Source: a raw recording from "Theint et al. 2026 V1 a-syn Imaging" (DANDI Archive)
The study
Lewy body dementias involve alpha-synuclein aggregates in cortical neurons and impaired visual perception. The authors inject primary visual cortex (V1) of Thy1-jRGECO1a mice with alpha-synuclein pre-formed fibrils, which seed aggregates, or a control solution, then image the awake mice through a cranial window over the following months.

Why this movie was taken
It is one of many recordings collected to compare activity between treatments and over time; it was not chosen for what it shows. The mouse is awake, head-fixed, before a black screen, 5 months after injection; which injection it received is not stated. Upper layers of V1, depth not given. Left: jRGECO1a fluorescence, brighter when neurons and their processes fire; aggregates are not reported. Right: same field, rise above each pixel's 30th percentile in this clip (dF/F), black 0% to white +66%; faint flickering grain is photon noise. The clip covers 59.6 s (150 frames, about 0.4 s apart), taken from raw frames 900-1499 of 3000 at 10 Hz, 4 averaged per frame, so faster changes are blurred. Pixels 1.1 µm. Frames were rigidly aligned (shifts up to 7 raw px); motion in depth remains, and bleaching is uncorrected. No stimulus is given.

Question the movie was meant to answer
Which cells or processes in this field show spontaneous calcium signals, how often, and are they isolated or shared across the field?

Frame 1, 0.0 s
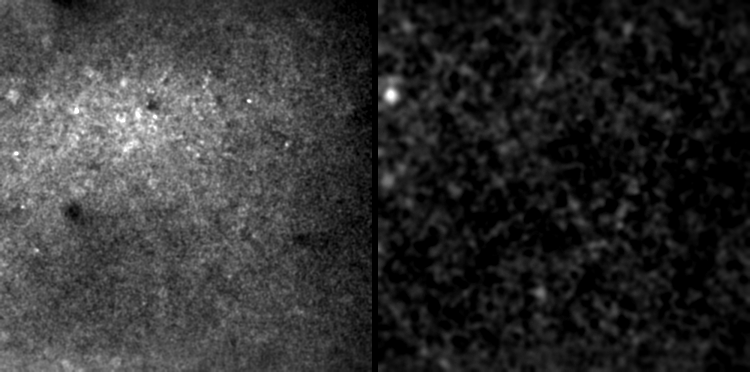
The field is the upper cortex of V1 in an awake mouse, where the Thy1 promoter drives jRGECO1a mainly in excitatory pyramidal neurons. In these cells, spikes open voltage-gated calcium channels, calcium binds the sensor and fluorescence rises, then falls as calcium is pumped out. In Thy1-jRGECO1a mice the average half-decay after a visual response was only 0.11-0.18 s (PMC6181368), so a short burst may fill a single 0.4 s frame. Fine dendrites and axons blend into a diffuse neuropil glow, and the dark gaps in it are probably blood vessels running through the plane. With only a black screen in view, activity should come mostly from recurrent cortical input and the animal's arousal or movement. The recording asks whether such firing is sparse or shared; fibril-seeded alpha-synuclein could alter it, but neither treatment nor aggregates can be read here.

At this moment the network is largely quiet. One compact structure at the lateral edge of the field stands well above its own baseline and is also bright in the raw fluorescence, so probably a single cell body, or a thick dendrite in cross-section, is already in a calcium transient. A much weaker spot in the lower half of the field may be another, but it is close to the noise. Several sharp bright puncta show no matching rise, so their brightness is not evidence of firing; they may be lysosomes filled with sensor, as found for jRGECO1a in mouse V1 (PMC4846379), or other autofluorescent deposits. The neuropil shows no shared rise.

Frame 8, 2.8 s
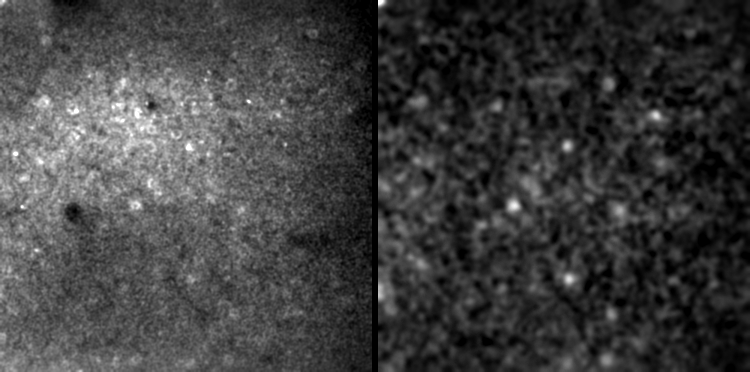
Individual neurons are now firing in loose succession rather than as one population burst. The first active cell had largely faded by 0.4 s. A different cell nearby then rose by 0.8 s and stayed bright through 2.0 s, far longer than jRGECO1a's decay after a brief burst, so probably a train of spikes. A neighbour about 70 µm away joined it at 1.2 s, and both stayed bright to 2.0 s before falling together at 2.4 s. Such overlapping trains make shared input plausible for this pair. Two cells well across the field, about 35 µm apart, joined at 2.0 s. Most of these had faded by 2.8 s, when a different, scattered set shows weaker rises.

Several responders look like small rings in the raw fluorescence, as expected of cell bodies whose sensor is excluded from the nucleus, which favours somata over dendrites. The neuropil glow follows its own course: it dips at 1.6 s, just when the pair is brightest, and is about 10% above baseline at 2.8 s. The sharp, calcium-silent puncta stay in focus through both changes, so the swings are more likely shared neuropil calcium than tissue leaving the plane.

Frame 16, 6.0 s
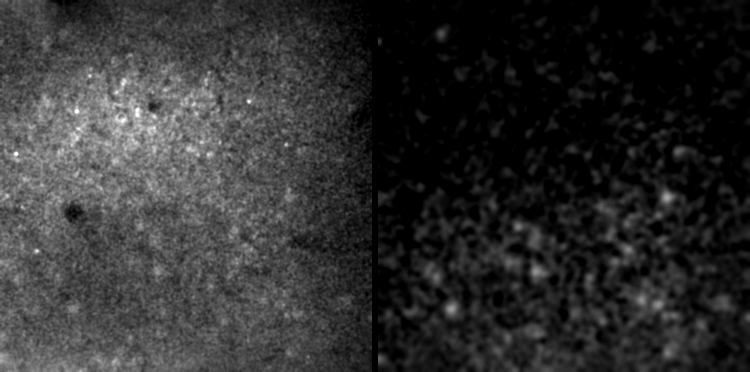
The neuropil rises as one, with scattered neurons firing inside that rise, before a short lull. At 3.2 s a ring-shaped soma in the brighter upper region lights up, while one in the lower half stays bright from 2.8 s. At 3.6 s the whole-field glow peaks about 16% above its baseline and the largest scattered set so far is active, including neighbouring somata near the lateral edge and several in the lower half. By 4.0 s the glow is back to about 4%, and a ring near the upper edge is among the few somata still bright. At 4.4 s almost none stands out.

A second lift follows at 5.2 s, about twice as strong in the lower half as in the upper half, with somata bright at the lower edge. It fades over the next 0.8 s, leaving the lower half still slightly raised at 6.0 s while the upper half has returned to baseline. Brief input shared across the field, then concentrated in part of it, would explain both lifts. The calcium-silent puncta stay visible throughout, so a change of tissue plane is a weaker explanation.

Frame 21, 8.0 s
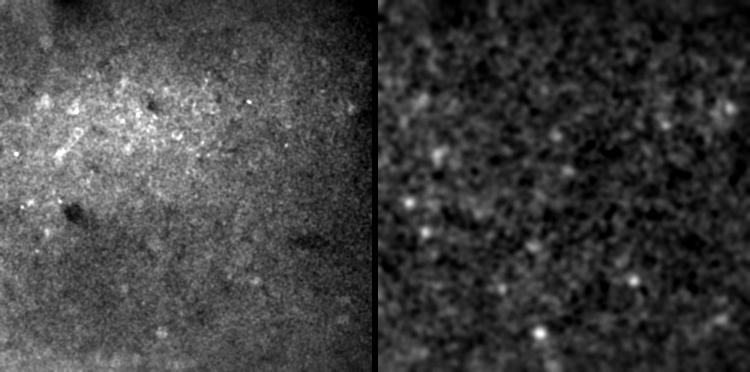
Firing changes membership, but it briefly gathers in one neighbourhood. Separate cells near the middle and lower field rise at 6.4 and 6.8 s, then fade. At 7.6 s several compact structures near the dark, probably vascular gap brighten together with an elongated process, probably a dendrite lying in the plane. By 8.0 s these have dimmed without vanishing, the process to roughly two thirds of its peak rise. That graded fall is expected as firing tapers and calcium is cleared, and the calcium-silent puncta stay sharp, so a local burst is better supported than movement in depth. Neighbours sharing local input could explain the grouping.

A soma low in the field is bright at 7.2 s, weak at 7.6 s and bright again at 8.0 s. With a half-decay well under a frame in these mice, two bursts of spikes fit this course without the cell leaving focus. The diffuse lower-half rise had already been fading since 5.2 s and is no longer distinct by 6.4 s.

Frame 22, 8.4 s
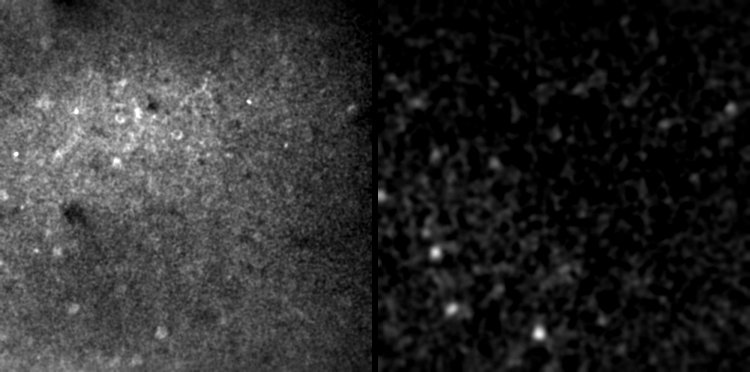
The local burst near the vascular gap dies down while other neurons take over. Its compact members are now faint, and the elongated process keeps only a weak remnant in the same place. The process has therefore dimmed over three successive frames, which fits a dendritic calcium signal being cleared. The calcium-silent puncta remain sharp and most of the resting structure is preserved, so an exchange of tissue planes is not needed to explain the turnover.

The surrounding neuropil glow falls at the same time from about 10% to 2% above baseline, most in the upper half, so shared drive probably dropped as the burst ended. Two somata in the lower half, about 65 µm apart, newly stand out against that fall, which makes fresh firing in them plausible. The soma low in the field is at its brightest after a second raised frame. Because the sensor decays quickly, this fits continued spiking better than slow clearance.

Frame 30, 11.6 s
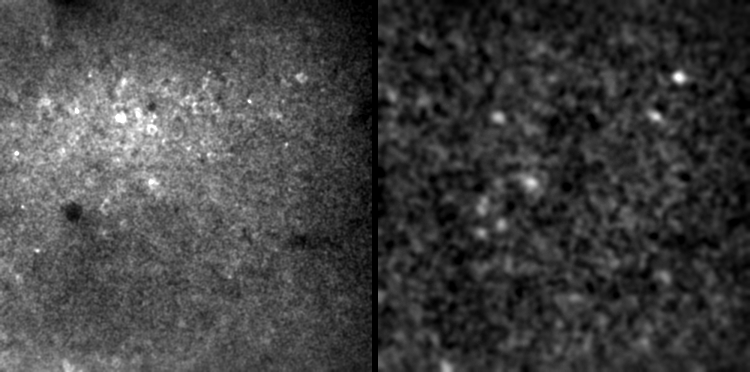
Neurons keep firing in small, shifting subsets, now mostly in the upper and middle field. The low soma dims at 8.8 s and is gone by 9.6 s. The other two lower somata fall to less than half of their rise at 8.8 s and are near baseline at 9.2 s, so ordinary calcium clearance is enough to explain their loss.

The firmest evidence for spiking is one upper soma, raised from 9.6 s through 10.8 s, and another that builds from 9.6 to 10.4 s while the surrounding glow falls. The second sits where one of the two far cells fired at 2.0 s, so it is probably the same neuron active again. At 11.2 s two ring-shaped somata near the large vascular gap, roughly 55 µm apart, brighten together. One is dimmer at 11.6 s while the other holds, so even if common input started both, their spike trains differ.

At 11.6 s separate cells rise across the field as the glow climbs to about 12% above baseline. The calcium-silent puncta stay sharp through the irregular lifts and dips, which favours real, brief changes in shared neuropil activity.

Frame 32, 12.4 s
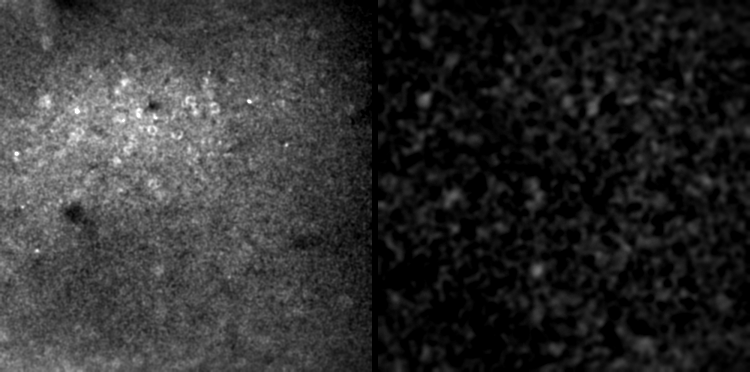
Shared neuropil activity probably peaks and then drops, with a few neurons firing through the change. At 12.0 s the glow reaches about 13% above baseline, one of the two brightest cells far to the side is nearly gone and the other is fading, and two ring-shaped somata about 30 µm apart in the upper field rise together. Compact signals near the large vascular gap outlast the first step. At 12.4 s almost everything drops, and the glow falls to about 2% above baseline.

The ring-shaped somata of the upper field stay in the same places, and the calcium-silent puncta stay as sharp as before. The tissue therefore held close to one plane, and a pause in neuropil input with most somata falling silent is a better explanation than depth motion. In other work, modulations of V1 neuropil that are independent of the stimulus are coherent across the cortical surface (PMC5519560), which this fall resembles.

Against it, one lower-field soma that appeared at 12.0 s stays raised, the best candidate for continued spiking. The paired somata remain faintly above their surroundings, compatible with calcium clearance.

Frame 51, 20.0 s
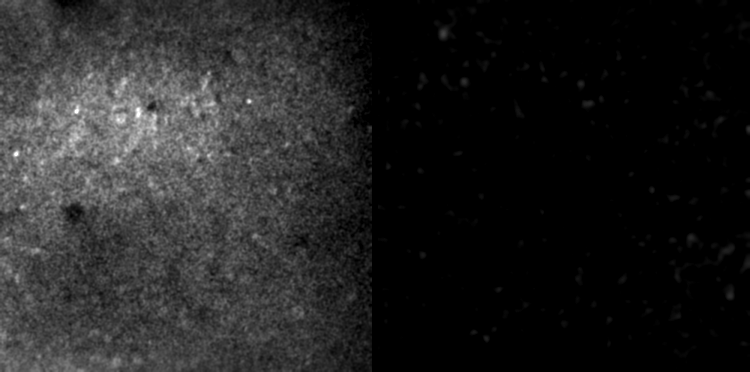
The two upper neurons that fired together in the first seconds do so again. The first rises at 13.2 s and both are bright at 13.6 and 14.0 s while most of the field stays near baseline, then both fall at 14.4 s. The same pair, about 70 µm apart, firing in two separate overlapping trains is good evidence for shared input or direct coupling. Several lower somata are active at the same time, one of them from 13.6 s with a gradual fall to 14.8 s.

Other firing is separate. An upper soma visible at rest flares at 12.8 s and again, more weakly, at 14.8 s. The soma low in the field that fired near 8 s is bright again at 16.4 and 16.8 s. At 18.8 s a ring-shaped soma and a weaker neighbour roughly 40 µm away rise together, and a faint cell near the upper edge is raised through much of 17.6 to 20.0 s.

A real shift of tissue plane occurs at 18.0-18.4 s, when somata give way to streaks and even the calcium-silent puncta fade. At 20.0 s those puncta are sharp again, yet the glow is about 8% below baseline. This field-wide low, ending several seconds of weak glow, is therefore more likely reduced neuropil activity.

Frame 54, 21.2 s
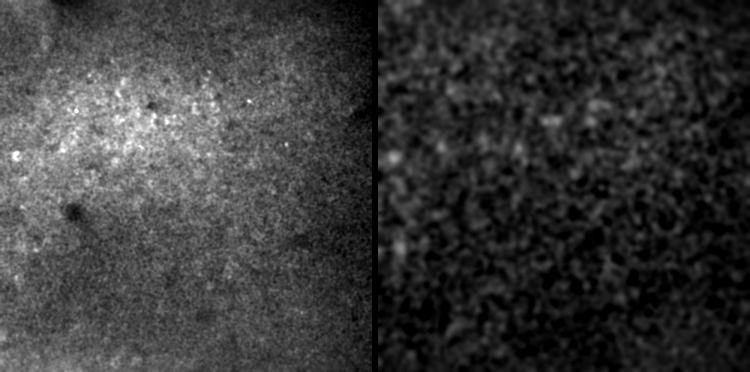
The neuropil glow returns within 0.4 s of the field-wide low and keeps rising to about 7% above baseline at 21.2 s. The calcium-silent puncta are equally sharp before and after, so returning shared drive is a better explanation than tissue moving back into the plane.

The strongest candidates for firing are two somata at the lateral edge, about 130 µm apart. The lower one is bright at 20.4 and 20.8 s, and the upper one joins at 20.8 s. Both far exceed the general recovery, which fits staggered spiking more than one shared onset. By 21.2 s the upper one is dimmer but still a visible ring and the lower one is nearly gone; clearance within a frame is expected of this sensor. The lower soma had also been raised weakly around 18.0-19.2 s, so it is probably firing repeatedly. Three somata near the upper vascular gap rise more weakly over the same frames. One of them is the ring-shaped soma that fired at 18.8 s and is still raised, so its renewed firing is the best supported of the three.

The upper edge soma appears within a few micrometres of a sharp punctum visible at 20.0 s, so at least that punctum may belong to, or overlie, a living neuron.

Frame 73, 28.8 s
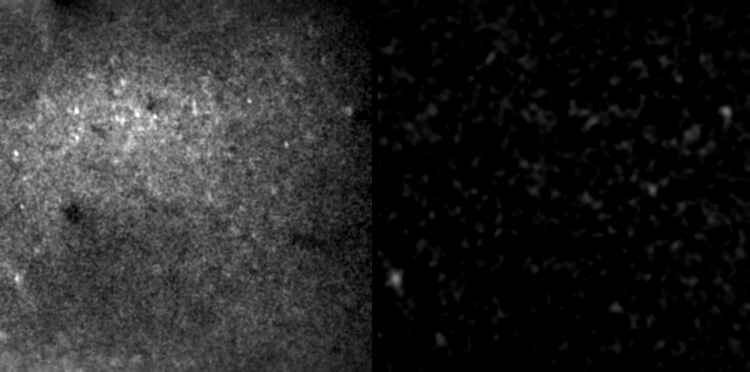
One neuron now fires again and again. The soma at the lower edge, active at 20.4 s, brightens at 23.2 s, at 25.6-26.0 s, at 26.8-27.2 s and at 28.4-28.8 s, fading in between. A sharp calcium-silent punctum beside it stays visible through these rises and falls, so repeated spike bursts fit better than a cell drifting through focus. The seconds-long spacing could reflect its own excitability or a recurring input.

Ring-shaped somata near the upper vascular gap take turns rather than firing as a group. One rises at 23.6 s; another, about 40 µm away, is bright at 24.0-24.4 s and again at 27.6 s; a third stands out at 25.2 s. Such turnover among neighbours favours separate spike trains.

Elsewhere firing is isolated. A lower-field soma is bright at 22.4 and 22.8 s, and a soma at the far lateral edge rises at 22.4-22.8, 26.4, 28.0 and 28.8 s. The far-edge cell is visible mainly when the glow is low, so contrast or focus could still contribute to it. The neuropil stays within a few percent of baseline, so these bursts happen without any strong field-wide rise.

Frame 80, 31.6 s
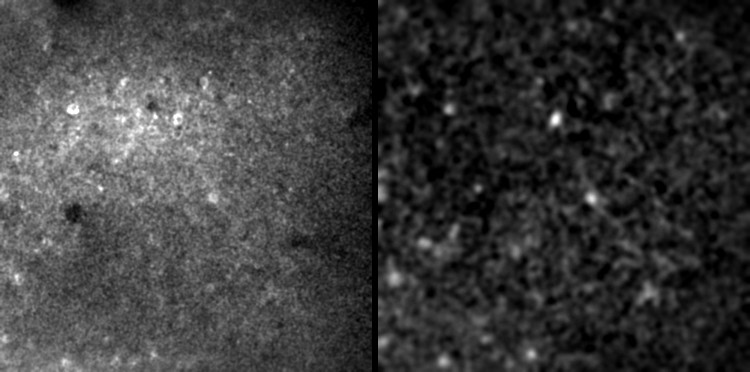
Firing continues in individual somata, and two neurons about 85 µm apart show a plausible shared onset: both are raised at 29.2 s and strengthen at 29.6 s while the surrounding glow declines, which favours spiking over general brightening. They then part. One fades gradually to 30.4 s, which suggests spiking that tapers off. The other is gone at 30.0 s, as a short burst would be with this fast sensor. That second cell is bright again at 31.2 and 31.6 s, and the calcium-silent puncta stay sharp throughout, so it probably fired again.

Beside the upper vascular gap, one ring-shaped soma brightens at 30.4 s; a neighbour about 15 µm away rises weakly at 30.8 s and strongly at 31.6 s. Close neighbours are thus probably spiking separately.

The lower edge soma is bright again at 29.2 s, extending its run of bursts, and is raised once more at 31.6 s. The neuropil glow climbs at 31.6 s to about 9% above baseline, with weaker rises in many places. Because the puncta stay in focus, this lift probably includes a brief shared increase in neuropil activity.

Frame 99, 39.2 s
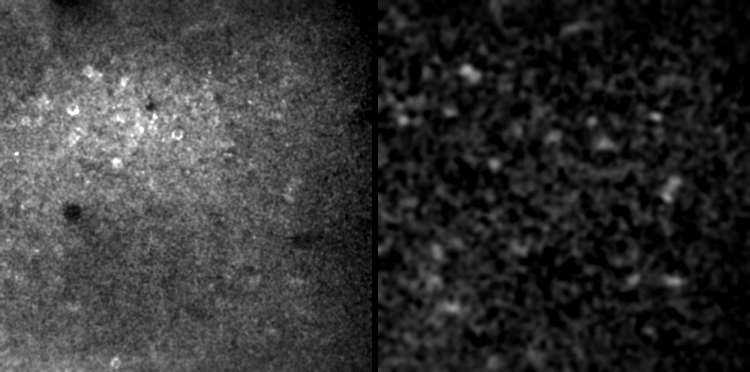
Repeated firing in single neurons dominates, with one brief pairing. At 32.0 s the tissue truly shifts, since even the calcium-silent puncta fade, but they return by 32.4 s. At 32.8-33.2 s the ring-shaped soma that fired at 24 and 27.6 s is bright while the glow is near baseline, so it is spiking again. The lower edge soma flares once more at 32.8 s and is lost by 33.2 s.

Diffuse glow lifts across the field at 35.2 s to about 13% above baseline, with the puncta still sharp, and is almost gone one frame later. A short, shared neuropil event, perhaps linked to arousal, fits better than depth motion. Two upper somata roughly 50 µm apart are raised then. One of them climbs again at 36.0 s and peaks at 36.4 s, after the field-wide event, so its own firing outlasts the shared drive.

At 36.8 s two mid-field somata about 65 µm apart far exceed the glow. One persists to 37.2 s and both are gone by 38.0 s. Shared input is plausible, but the puncta dim somewhat in these frames, so a small plane shift may contribute. The far-edge soma is bright at 36.4 and 37.2 s, now amid raised glow. By 39.2 s only weak, scattered rises remain.

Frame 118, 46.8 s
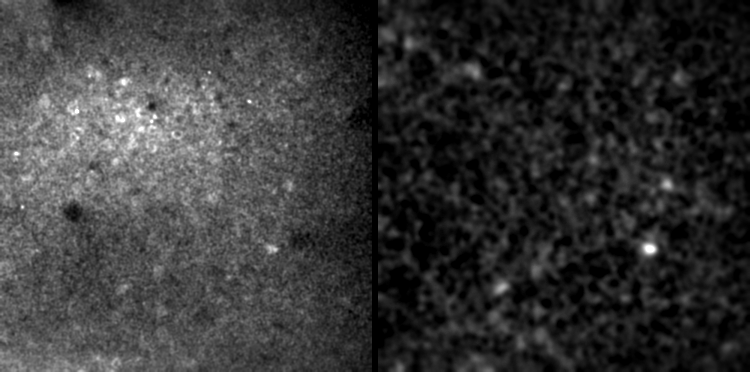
Firing passes through four neighbouring neurons on the far side of the mid-field. One soma is bright at 44.4 s. A second, about 35 µm away, dominates at 45.6 s and stays raised through 46.8 s. A third, close beside the second, builds at 46.0 s and peaks at 46.4 s, and a fourth is the brightest cell at 46.8 s. All lie within about 70 µm. The second cell holds its signal while the glow around it falls, so with this fast sensor it is probably still spiking, not merely clearing calcium. A local recurrent chain could link the four, but a single sequence may be coincidence.

Before this, firing appears more isolated. A ring-shaped soma already visible at rest brightens at 40.4 s with a second cell about 50 µm away that is bright from 40.0 s. A lower-edge soma is active at 41.6 and 42.0 s, and an upper far-side soma at 43.2 s. The tissue shifts briefly at 42.8 s, when the calcium-silent puncta dim.

From 44.4 to 46.0 s the neuropil glow stays 8-11% above baseline, with a long process, probably a dendrite, visible at 45.6 s. The puncta are in focus during this plateau, so more than a second of raised shared drive is the likelier cause.

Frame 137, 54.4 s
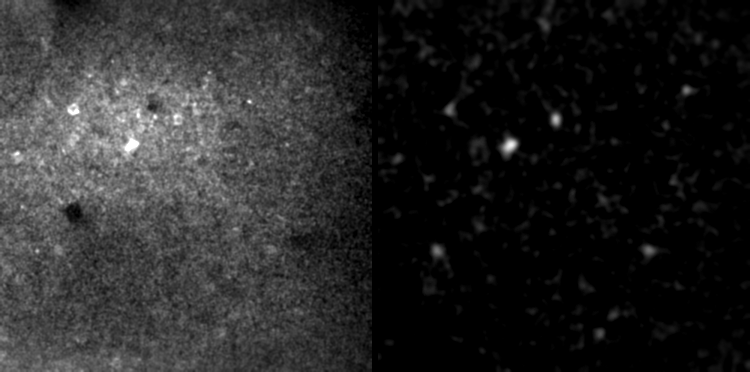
Several scattered neurons fire in an overlapping cluster, after which neuropil activity drains away. A far-side soma still active from 46.8 s is joined by a mid-field soma and an upper-corner soma at 47.6 s and by one beside the large lower vascular gap at 48.0 s. Two lower-field somata and one near the lateral edge are strong by 48.4-48.8 s; the two lower ones were also bright together at 8.4 s. Staggered onsets like these suggest raised common drive more than one synchronous volley. Two far-side neurons then rise together at 49.2 s, and an upper soma flares strongly at 50.0 s.

The glow falls steadily from 11% above baseline at 48.0 s to 9% below it at 50.8 s. The puncta stay sharp during those three seconds, so this looks like waning shared activity, unlike the plane shifts at 51.2 s and 53.6-54.0 s, when the puncta dim. The lower edge soma fires again from 51.6 to 53.2 s. A ring-shaped soma flares at 52.0 s, and a neighbour about 17 µm away is bright from 53.6 to 54.4 s.

At 54.4 s the mid-field, gap and far-side somata of 48.0 s are raised together again, roughly 140 to 235 µm apart, while the glow is low. The mid-field cell had been brightening since 53.6 s and the other two are weaker, so a common input is possible but modestly supported.

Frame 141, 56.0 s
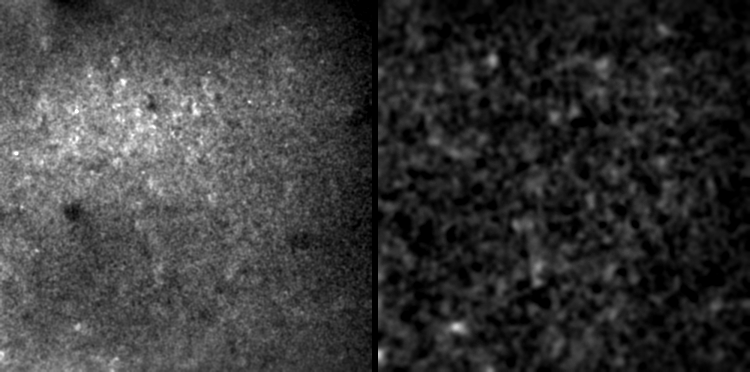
The co-raised group fades quickly, as expected of brief bursts in these mice, where the sensor's half-decay is well under a frame. The mid-field soma falls sharply by 54.8 s and keeps a faint residue to 55.2 s; the far-side soma dims in steps over the same time, and the soma beside the gap drops within a frame. Their different courses argue for separate spike trains ending at slightly different moments. The tissue returned to its usual plane by 54.4 s and stays there, so focus need not explain the losses.

Two neurons do not follow that decline. A lower-field soma strengthens at 54.8 s while the glow falls, then is lost by 55.2 s, making a brief spike burst plausible. A soma beside the upper vascular gap, strongest at 54.0 s, drops to a weak plateau that lasts to 56.0 s through both low and high glow, which favours continued low-rate spiking.

At 56.0 s the neuropil lifts across the whole field to about 7% above baseline, with a lower-edge soma brightest and a long process, probably a dendrite, in view. The calcium-silent puncta stay sharp, so a shared rise in neuropil activity, perhaps with arousal, is more likely than a shifted plane.

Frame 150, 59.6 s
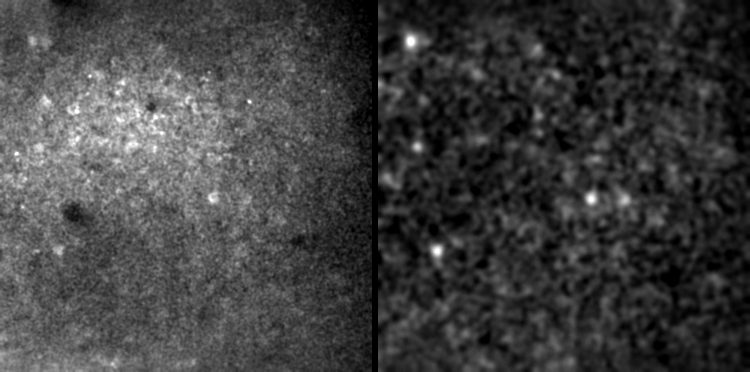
The network ends on its strongest shared rise of this interval. At 59.6 s four compact somata stand out, with a weaker neighbour beside one of them, while the glow climbs to about 11% above baseline. The brightest three, at the upper corner, mid-field and beside the large lower vascular gap, lie roughly 180 to 260 µm apart. The upper-corner and gap somata were also both bright at 48.0 s, which strengthens the case for shared input to those two. The calcium-silent puncta stay sharp, so a plane shift is unlikely to have revealed them, but the clip ends before any decay.

The mid-field soma here is not the one raised at 48.0 and 54.4 s; it lies about 105 µm away. It is a ring in the raw fluorescence, and was also raised at 57.6 and 58.0 s, faded at 58.4 s, and returned at 59.6 s. Two firing episodes are likely, and it also fired at 29.6, 31.2 and 46.0 s.

Other firing is brief. A group at 56.8 s is gone within 0.4 s, which the sensor's fast decay allows. At 58.0 s several weaker somata brighten together, one of which peaks at 58.4 s beside a second cell about 80 µm away. Somatic firing remains sparse, but it rides on brief field-wide changes in neuropil activity.

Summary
Pyramidal neurons in upper V1 express jRGECO1a. Spikes admit calcium, the sensor brightens, and in Thy1 mice half of the signal is lost in about 0.11-0.18 s (PMC6181368), so brief bursts often fill one frame. With only a black screen in view, firing probably reflects recurrent input and arousal. Neurons brightened in small, changing subsets while most of the field stayed near baseline. The best-supported single-cell activity is a lower-edge soma that fired about ten times, mostly between 18 and 33 s and again at 51.6-53.2 s. The best-supported shared event is an upper pair about 70 µm apart, bright together at 1.2-2.0 and 13.6-14.0 s. Neuropil glow rose field-wide by 11-16% at 3.6, 12.0, 35.2, 45.6 and 59.6 s, and fell 8-9% below baseline at 20.0 and 50.8 s. Sharp calcium-silent puncta stayed in focus at these times, so the swings probably reflect shared neuropil calcium. Clear plane shifts, when the puncta faded, were few: 18.0-18.4, 32.0, 42.8, 51.2 and 53.6-54.0 s. Arousal was not measured. The movie cannot show whether alpha-synuclein aggregates affected any of it.

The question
Scattered cell bodies, many seen as rings, give spontaneous signals, most lasting one or two frames. Of about 165 compact sites with clear rises, about half rose once in the minute and a few rose eight to ten times. Firing is sparse but not fully independent: the number of active sites varied about twice as much as with randomly shifted traces, even with out-of-focus frames left out, and tended to be higher when the glow was high. No frame shows more than a small fraction of sites active. The neuropil carries the most widely shared signal. One elongated process, probably a dendrite, rose at 7.6 s and faded gradually; other processes, at 45.6 and 56.0 s, are less certain. Exact rates depend on the threshold used, and brief or weak events may be missed.

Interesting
1. Two upper somata about 70 µm apart fired in overlapping trains at 1.2-2.0 and 13.6-14.0 s, and an upper-corner soma and one beside the lower vascular gap, about 230 µm apart, were both bright at 48.0 and 59.6 s. They could belong to recurring ensembles. Confidence is moderate for the first pair and low for the second, because each coincided only twice and the second member of the first pair and the gap soma also fired alone. Test co-activity against time-shuffled data in the full recording.

2. Close neighbours brighten separately: somata about 15 µm apart at 30.4 and 31.6 s, and about 17 µm apart at 52.0 and 53.6-54.4 s. They may receive different inputs. Confidence is moderate for separate timing, low for the cause. Longer recordings with depth correction and visual tuning would test this.

3. Several sharp puncta stay bright without following the neuropil glow. jRGECO1a puncta co-localise with the lysosomal marker LAMP-1 in mouse V1 (PMC4846379) and accumulate in Thy1 lines (PMC6181368); lipofuscin is an alternative. Confidence in either identity here is low. Test with spectral imaging, sensor-negative littermates and LAMP1 staining, then compare treatments, since lysosomes help degrade alpha-synuclein.

